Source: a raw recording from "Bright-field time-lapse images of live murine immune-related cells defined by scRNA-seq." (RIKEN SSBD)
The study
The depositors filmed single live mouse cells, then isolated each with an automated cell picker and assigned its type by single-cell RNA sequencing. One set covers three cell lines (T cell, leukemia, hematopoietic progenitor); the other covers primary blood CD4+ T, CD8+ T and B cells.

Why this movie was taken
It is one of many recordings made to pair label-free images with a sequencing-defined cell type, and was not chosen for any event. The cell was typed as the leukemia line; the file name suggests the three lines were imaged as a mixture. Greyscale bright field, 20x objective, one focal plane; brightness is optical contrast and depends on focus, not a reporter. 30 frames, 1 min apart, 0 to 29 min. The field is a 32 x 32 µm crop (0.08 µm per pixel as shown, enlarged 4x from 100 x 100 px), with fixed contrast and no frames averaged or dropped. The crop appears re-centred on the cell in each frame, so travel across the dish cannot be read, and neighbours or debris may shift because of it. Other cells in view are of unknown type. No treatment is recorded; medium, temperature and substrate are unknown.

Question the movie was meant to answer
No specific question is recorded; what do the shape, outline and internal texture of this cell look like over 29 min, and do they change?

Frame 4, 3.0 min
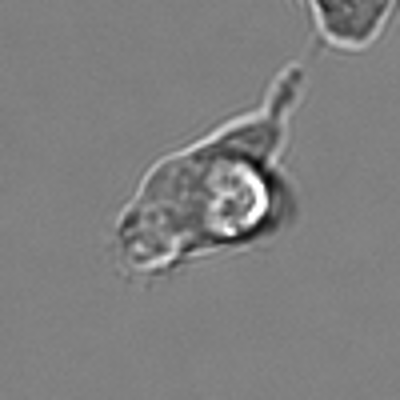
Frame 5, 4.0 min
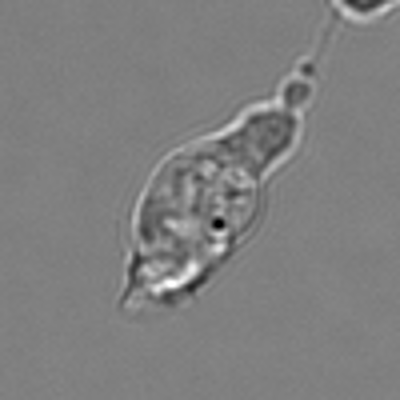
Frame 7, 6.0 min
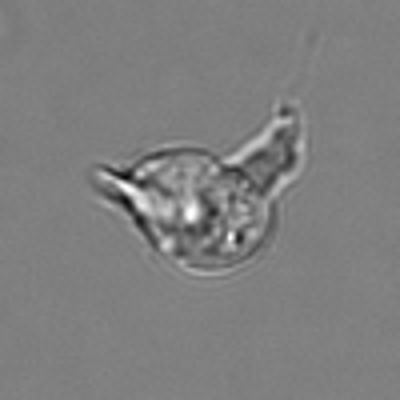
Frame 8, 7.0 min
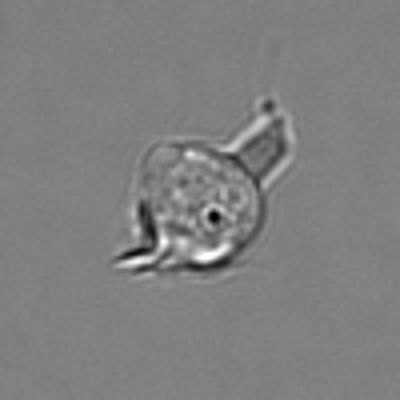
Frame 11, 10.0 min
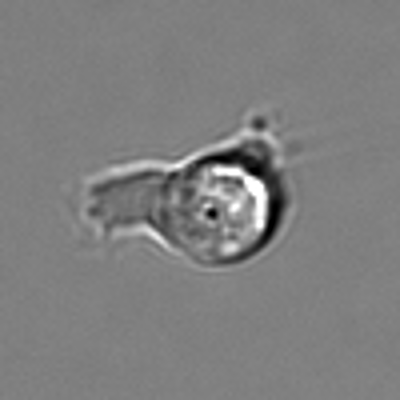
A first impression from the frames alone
The cell hunches toward its tail at 3, 10, 17 and 24 min, suggesting a cycle of about 7 min. The frames show a tall, strongly refracting dome or crescent gathered on the tail side at 3, 10, 17 and 24 min. At 3, 10 and 17 min a flat, low-contrast lobe lies opposite the tail. At 24 min a narrower folded protrusion takes that place. One minute later each time (4, 11, 18, 25 min) the dome or crescent has gone and the body is flatter and granular. Blurred, lifted folds precede three of the four events (2, 16, 23 min). The notes call this irregular cycling, but the equal spacing suggests a relaxation oscillator, with squeezing at the rear, release and forward filling. Actomyosin and Rho systems can oscillate on scales of minutes in other cells; that mechanism here is inference. Weak points are that the pattern was found after the fact, there are only four events, the 24 min event is atypical, and other refracting states occur between them (15, 16, 23 and, away from the tail, 28 min).

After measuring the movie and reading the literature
Repeated cell hunching; seven-minute rhythm not established
In one film of one mouse leukemia cell, the cell bunched into a dome near its tail in at least three frames and was flatter a minute later, but four chosen events at one picture per minute cannot show a seven-minute clock.

The tests that would decide this, filming every few seconds, a longer film, and myosin or Rho reporters, cannot be run on these data. Several tests that could be run went against a seven-minute clock.

This one cell keeps a knob-like tail for half an hour, at first ending at a neighbour, while the rest of its body changes shape almost every minute. The first reader saw it heap toward the tail every seven minutes. The heaping is real: in three of four named events (3, 10, 17 min) a bright-and-dark dome sits beside the tail and a thin lobe extends the other way. Tail-half contrast is about 36, 45 and 36, then 14-20 a minute later. The fourth event, 24 min, is weaker (28), covers the tail and lacks the lobe. Stable background and a tail halo independent of the domes argue against focus drift. Enlarging and re-centring cannot make domes, though one-minute sampling can make a false slow rhythm.

For a clock, tail-half contrast has a lag-7 autocorrelation of 0.47 (p 0.004 for any lag 4-12; p 0.017 over six measurements). Against it, neutralising the single 10 min frame removes significance (p 0.66), neither half of the film is significant alone, and rank or clipped versions give p 0.055-0.070. Predicting 17 and 24 min from the first two events is borderline (p 0.05-0.18) and not independent. Other heaped states occur at 14-16, 21, 23 and 28 min, and tail-minus-front peaks at 3, 10, 14, 17, 21 and 24 min suit 3-4 min spacing as readily. Choosing four events from eight to eleven candidates gives an evenly spaced set 15-52% of the time by chance. Area, front and whole-body contrast add no corrected support.

None of five other movies, three of the same line, shows the rhythm, but those cells also lack comparable switching, so they are a weak test.

The best reading is irregular amoeboid cycling between heaped and spread forms, sampled too slowly. Human leukemic lymphocytes can change form within 20 s (PMC3995717). The nearest known result is fly fat body cells, with about two rear-centred contractile waves in 20 min, described as stochastic (PMC12148041). Excitable Rho pulses also drive retractions on minute scales (PMC11378911). Here contraction, height and rear identity are inferred, not seen.

The record does not report this and no companion paper was found.

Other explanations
1. True ~7 min relaxation oscillator (about 12%). For: lag-7 0.47-0.49 on the full trace. Against: 3 full events plus 1 atypical, loss of significance without the 10 min frame, extra peaks at 14 and 21 min, weak spectral and whole-body support, 0 of 5 other movies.
2. Faster rhythm, about 3.5 min or aliased from below 2 min (about 13%). For: tail-minus-front peaks spaced 7, 4, 3, 4, 3; best lag 4 in the second half of that trace; periods near 70, 52.5, 32 or 28 s would alias to 7 min. Against: spectral p 0.18; no fast data.
3. Focus drift, crop, file or display artefact (about 2%). Against: stable background, no duplicates, tail halo independent of the domes, flat and domed regions in one frame.
4. The cell rolling or swinging at its tether, showing a fixed tall part from different sides (about 3% as the whole explanation). For: the dome lies off the tail at 23 and 28 min, and granules move. Against: lobe and outline themselves change. One focal plane cannot exclude a contribution.

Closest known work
NEAREST: PMC12148041 (opened). Drosophila fat body cells swim with contractile cortical actin waves, 91% peaking in the rear half, an average of two waves per 20 min, causing rounding or elongation; called both periodic and stochastic. Same: repeated minutes-scale events toward one end with shape change. Differs: species, cell, tissue, actin imaged, no fixed 7 min cycle. Left as new: only that one mouse leukemia-line cell shows repeated tail-side doming; the 7 min period would be new but is not established.
PMC3995717 (opened at passages): cultured human CLL lymphocytes switch between circular and irregular shapes in under 20 s. Same: leukemic cell shape cycling. Differs: human primary cells, faster, no tail-side dome period.
PMC7380942 (opened at passages): Rho/Rac waves; RhoA spikes when a wave reaches the rear, then retraction. Same: rear cycle mechanism. Differs: mesenchymal migration; model wave at the rear at 1518 s.
PMC11378911 (opened at passages): excitable Rho pulses in endothelial retractions, buildup from about 6 min before retraction. Same: minutes-scale excitable contraction. Differs: spread cells, local edges.
PMC7010256 (not opened; abstract): CLL cells polarise; no cycle in the abstract.

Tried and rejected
Whole-body contrast, area, front-half contrast and low-contrast area as independent support: no corrected lag-7 peak. AR(1) null and block shuffles: the full-trace peak stays significant, so slow drift does not explain it. Split halves, event deletion, clipping, ranks and forward prediction: mostly non-significant or borderline. First segmentation merged the neighbour at 0-4 min; later calls cut it off, but 0-2 min regions remain rough. Scoring was not truly blind: tail positions were placed by hand from displayed frames. Frames were not averaged or dropped; the 4x enlargement and per-frame re-centring cannot create domes or a 7 min lag, but re-centring hides travel and the 1 min sampling can create a false slow period.

